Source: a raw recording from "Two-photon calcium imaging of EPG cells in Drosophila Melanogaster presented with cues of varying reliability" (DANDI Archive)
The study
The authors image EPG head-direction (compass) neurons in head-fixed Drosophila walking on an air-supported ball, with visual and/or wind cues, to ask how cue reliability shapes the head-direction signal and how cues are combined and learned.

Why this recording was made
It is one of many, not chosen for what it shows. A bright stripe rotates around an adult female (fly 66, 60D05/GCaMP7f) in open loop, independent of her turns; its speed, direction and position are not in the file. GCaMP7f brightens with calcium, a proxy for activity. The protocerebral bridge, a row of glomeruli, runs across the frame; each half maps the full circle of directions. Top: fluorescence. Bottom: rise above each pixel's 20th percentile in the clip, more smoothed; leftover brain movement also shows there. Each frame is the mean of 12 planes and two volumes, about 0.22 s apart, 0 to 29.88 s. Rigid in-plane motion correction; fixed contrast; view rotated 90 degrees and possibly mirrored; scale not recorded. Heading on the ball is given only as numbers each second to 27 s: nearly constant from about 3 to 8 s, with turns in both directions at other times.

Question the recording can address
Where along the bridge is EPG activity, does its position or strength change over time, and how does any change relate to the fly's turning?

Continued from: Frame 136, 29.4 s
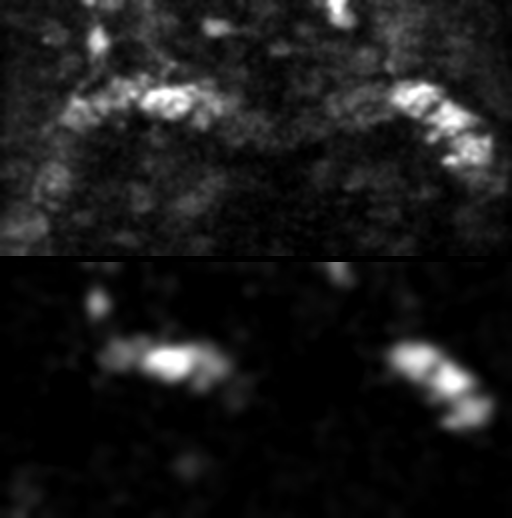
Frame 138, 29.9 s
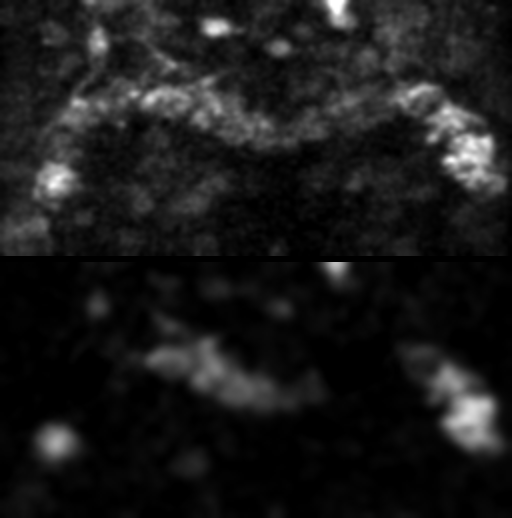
The compass bump slides on toward the seam of its map, broadening as it arrives. In half A, the peak passes to the next outer glomerulus by 29.7 s while the inner ones fade. In half B, the strong mid-map peak dims, calcium spreads toward the midline, and the outer end lights up and keeps brightening. The glomeruli between that outer end and the old peak stay dim, so this is probably one bump wrapping around the map's ends rather than activity spreading along the bridge. Average calcium along the bridge hardly changes and the bump weakens by only about a fifth, so this is milder than the earlier collapses.

The estimate covers another 70 to 80 degrees in 0.4 s. Since about 27.5 s it has travelled more than two thirds of a circle in one direction, toward A's outer end, accelerating on the way. Earlier slides in this direction went with falling heading, so one sustained turn acting through PEN neurons is a reasonable guess; the stripe is the alternative, and headings are missing here.

The seam has now been approached from both sides, so its repeated visits do not add up to steady one-way travel.

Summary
EPG neurons hold the fly's heading estimate as one calcium bump, shown as matching peaks in the two halves of the bridge (A and B) that keep their spacing as they travel. Known circuitry suggests that local excitation sustains the bump, Delta7-mediated inhibition suppresses rivals, PEN input turns it (PMC5440168) and ring neurons tie it to visual cues; only EPG activity was imaged. The bump travelled both ways. It slid toward A's outer end at 0.7 to 1.1 s, collapsed by 2.8 s, sat at the map's seam from 3.3 s and shifted 120 to 140 degrees at 4.4 to 5.0 s. It then slid toward B's outer end across the seam to mid-map by 10.5 s, collapsed at 13.1 to 14.4 s, and swung the same way at 15.5 to 16.1 s. It reversed from 17.4 to 20.5 s, advanced to 22.2 s, reversed again to 23.6 s, switched to near the seam by 25.1 s, and after a false start ran toward A's outer end from 27.7 to 29.9 s.

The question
Largely yes. Matched peaks occupy mid-map at 5.0, 10.5, 16.1 and 22.9 s and the seam at 3.3, 9.4, 14.6 and 20.5 s; selectivity is lost near 2.8, 13 to 14.4, 22.0 and 24.9 s. Turning explains part of the motion. When the heading record rose (9 to 10, 15 to 16, 20 to 22 s) the bump moved toward B's outer end; when it fell (0 to 1, 17 to 18, 22 to 24 s) it moved toward A's. Second by second, bump and heading changes are opposite in sign (r about -0.47, with the bump moving roughly a third as far as she turned), and another recording of this fly agrees (r about -0.57). There are clear exceptions: a shift at 4.4 to 5.0 s and a slow drift from 5 to 9 s with heading steady, and almost no movement during a 163-degree turn from 10 to 12 s. The stripe may explain these, but its position is unknown, and no headings cover the end. The 5 to 6 s recurrence is not evidence for the stripe, because her own heading peaked near 10, 16 and 22 s.

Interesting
1. Activity follows movement or position. Average bridge calcium was about a third lower from 3 to 9 s, when heading was steady, and the 12.4 to 14.4 s collapse began as turning stopped. Yet the bump was also strongest at mid-map, where she turned most, so the two are confounded. In other work bump amplitude varies with angular velocity (PMC5440168). The pattern is fairly secure, the cause is not. Compare equal positions with and without turning, with fast ball data.

2. The bump under-responds to turns and sometimes moves without them. A stripe pulling against self-motion would do this, as would a weak bump drifting on its own. The low gain is fairly secure, given one-second headings. Align the bump with stripe position, repeat in darkness, then silence PEN neurons.

3. Most spots and a thin neurite outside the bridge are tuned to bump position, and three of them keep the same preferred position within about 20 degrees in a second recording. They are probably EPG cell bodies and neurites, so their changes do not reveal brain movement. Tuning is fairly certain, identity is not. Trace them anatomically and add a calcium-insensitive marker.

